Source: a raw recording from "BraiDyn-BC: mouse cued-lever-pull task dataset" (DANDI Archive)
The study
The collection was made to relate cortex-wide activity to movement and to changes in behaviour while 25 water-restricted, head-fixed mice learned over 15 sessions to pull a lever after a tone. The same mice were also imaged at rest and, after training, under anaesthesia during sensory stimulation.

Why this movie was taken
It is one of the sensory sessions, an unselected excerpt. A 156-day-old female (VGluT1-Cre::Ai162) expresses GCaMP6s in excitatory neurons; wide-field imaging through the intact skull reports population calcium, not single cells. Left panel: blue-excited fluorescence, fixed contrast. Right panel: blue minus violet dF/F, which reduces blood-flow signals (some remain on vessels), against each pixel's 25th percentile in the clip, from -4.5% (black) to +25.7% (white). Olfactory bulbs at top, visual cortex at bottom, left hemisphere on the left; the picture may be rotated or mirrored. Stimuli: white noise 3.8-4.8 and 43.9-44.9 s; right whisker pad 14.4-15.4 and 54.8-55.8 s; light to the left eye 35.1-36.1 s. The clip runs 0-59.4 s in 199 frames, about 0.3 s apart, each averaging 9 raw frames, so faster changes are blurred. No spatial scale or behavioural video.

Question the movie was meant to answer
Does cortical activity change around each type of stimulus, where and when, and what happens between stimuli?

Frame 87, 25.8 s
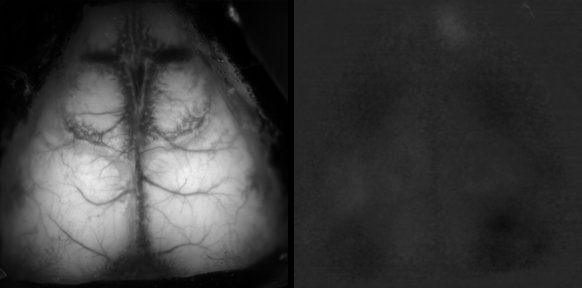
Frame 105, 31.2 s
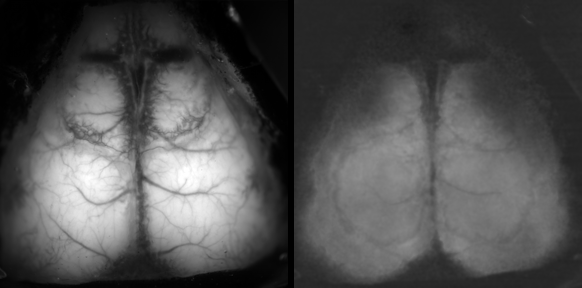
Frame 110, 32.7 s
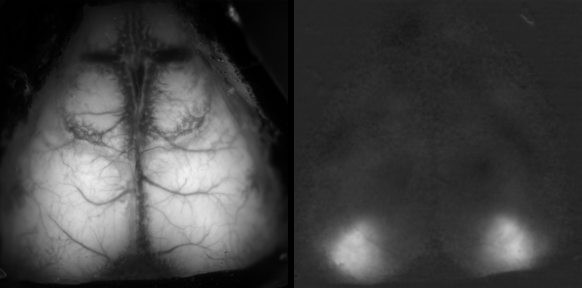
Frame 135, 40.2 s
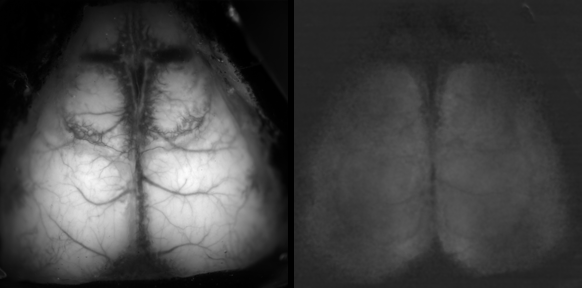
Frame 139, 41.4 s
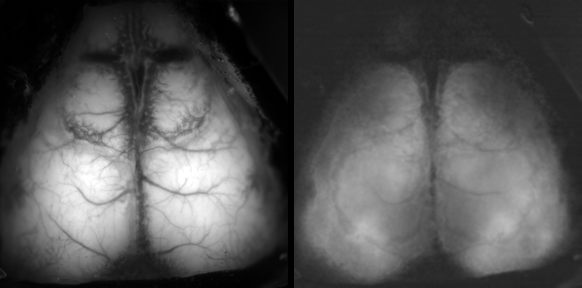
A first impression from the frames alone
Visual networks keep firing and intensify while the rest of dorsal cortex enters a deep silence. Seen: from 31.8 s two compact mirror-image visual foci brighten while every other area falls. At 33.9 s they are still strong, while parietal cortex is at the bottom of the display range. Established: under anaesthesia, up and down states often involve most of the cortex, but local ones occur. GCaMP6s decay alone cannot make a signal rise. Inference: a bilateral visual up state detached from the global cycle and outlasted it by at least 1.5 s, before the light at 35.1 s. Recurrent visual firing paired by callosal input, shared drive from visual thalamus, or an unlisted visual input could explain it. The coexistence of maximal visual activity with the deepest parietal low also allows active suppression of the surround, though coincidence is equally possible.

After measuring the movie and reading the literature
Both visual cortices stayed active while surroundings fell quiet
Once in a one-minute clip of an anaesthetised mouse, two small matching spots in the left and right visual cortex grew brighter and stayed active about two seconds after a slow wave had ended over the rest of the imaged cortex, with no logged light; the cause was not tested.

Under anaesthesia this mouse's cortex cycles between active and quiet periods every few seconds. At 29.7 s one wave starts in lateral and frontal areas and moves back, reaching visual cortex last. The reported event then follows, and it is real. From 31.8 s almost all cortex falls, yet two mirror-image foci at the position of primary visual cortex rise to 17.8% and are still at 11-13% at 33.9 s, when parietal cortex is at its floor. The foci shrink to about 1000 pixels each.

The usual artefacts fail. Visual cortex can fall as fast as parietal cortex, so slow decay cannot make the rise. Blue fluorescence alone shows it; implied violet moves the other way, though I could not see the violet channel itself. There is no drift, clipping at the foci or off-brain light step. Averaging to 0.3 s cannot create a two-second event.

It is rare in the material. Visual excess above 7 points occurs at 2 of 16 troughs here and 1 of 14 in the same mouse two days later. That second session has paired visual foci twice, but frontal cortex is partly active too and one event precedes a wave. A second mouse has weaker, left-dominant versions; a third has none that is bilateral. The full pattern was thus seen once. A 60 s excerpt gives no rate.

Several measurements limit the reading. In the repeat session non-visual pairs reach 6.2 against 10.5 for visual pairs, so visual cortex is not clearly special. The surrounding trough is second deepest of 16 and weak correlations lean towards suppression, but with a built-in bias; this is unsettled. Left-eye light favoured the right side in 5 of 5 trials in two other mice but 0 of 3 in this mouse, so two-sidedness does not exclude an unlogged light. Timing does speak against one: regular spacing would put it near 25 s. Adaptation after a long quiet spell fits this event but not others.

I judge (about 0.75) that this was a bilateral local up state outlasting a global wave. Location, pairing, rise and persistence are seen; firing, callosal or thalamic cause, and independence from light are untested.

The source paper, in the passages read, gives trial-averaged sensory maps only. Regional, callosum-dependent slow-wave activity is known (PMC5174115), as are front-to-visual calcium waves with homotopic coupling (PMC5648115) and local slow waves (PMC5401891). What remains is a clear single example of a known kind; the original studies of mirrored waves could not be opened.

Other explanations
1) Unlisted or stray visual input, about 0.17. For: foci in visual cortex; the gap from whisker to light (20.7 s) is about twice the others in this clip, so an unlogged stimulus is conceivable. Against: regular spacing puts it near 25 s, when visual cortex was low; the foci grow out of a global wave. Laterality: left-eye light favoured the right side in 5 of 5 trials in the two other mice, but in 0 of 3 in this mouse (35.1 s: no change of the existing right bias; 21.2 and 49.0 s: no right bias). Laterality therefore cannot exclude an unlogged light here, and light to both eyes is not excluded either.
2) Active suppression of the surround, about 0.05. Visual excess vs trough depth: r=-0.15 (16 troughs) and -0.37 (14 troughs), the sign suppression predicts but weak, and biased that way because excess contains the trough value. The trough is second deepest of 16, which is mildly in favour. Not settled.
3) Blood flow, sensor decay, motion or display artefact, about 0.03. Against: signal rises, implied violet opposite, drift 0.05 px, no clipping at foci. Averaging 9 frames (0.3 s) blurs onsets but cannot make a 2 s event; the per-pixel baseline shifts levels, not the opposite time courses; the display floor hides the trough's depth, which I read from blue.

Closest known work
Nearest opened: PMC5174115 (review by McVea, Murphy, Mohajerani; keyword passages). It summarises Mohajerani 2010 and 2013: slow-wave activity has regional distribution, and its synchrony between hemispheres is reduced without the corpus callosum. Same: regional, bilateral spontaneous activity under anaesthesia. Left as new: one visual pair brightening and outlasting a global wave by about 2 s. The originals PMC6632233 and PMC3928052 could not be opened, so they may already show it.
PMC5648115 (opened, passages): GCaMP6 in anaesthetised mice; delta waves from frontal to visuoparietal areas, anterior-posterior anticorrelation, homotopic coupling. Differs: correlation maps, not single events.
PMC5401891 (opened, passages): says slow waves may be local, as a continuum with global ones; analyses events over >=50% of cortex.
PMC7189682 (opened, passages): GCaMP6f slow waves, keeps only waves over >=75% of pixels.
PMC8790481 (opened, passages): human connectome model where adaptation gives local and global waves.
PMC9722264 and PMC5328594 (opened, passages): state-dependent waves; bilateral motifs; this event not seen in the parts read.

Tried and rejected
Rejected: sensor decay; drift, clipping, off-brain light step; an equal event in implied violet; response to the 35.1 s light (event is earlier). Tried without a clear answer: unlogged light by laterality (5 of 8 logged lights right-biased, 0 of 3 in this mouse); surround suppression; adaptation. An earlier statement that the 35.1 s light gave a right bias is withdrawn: the bias was there before it.

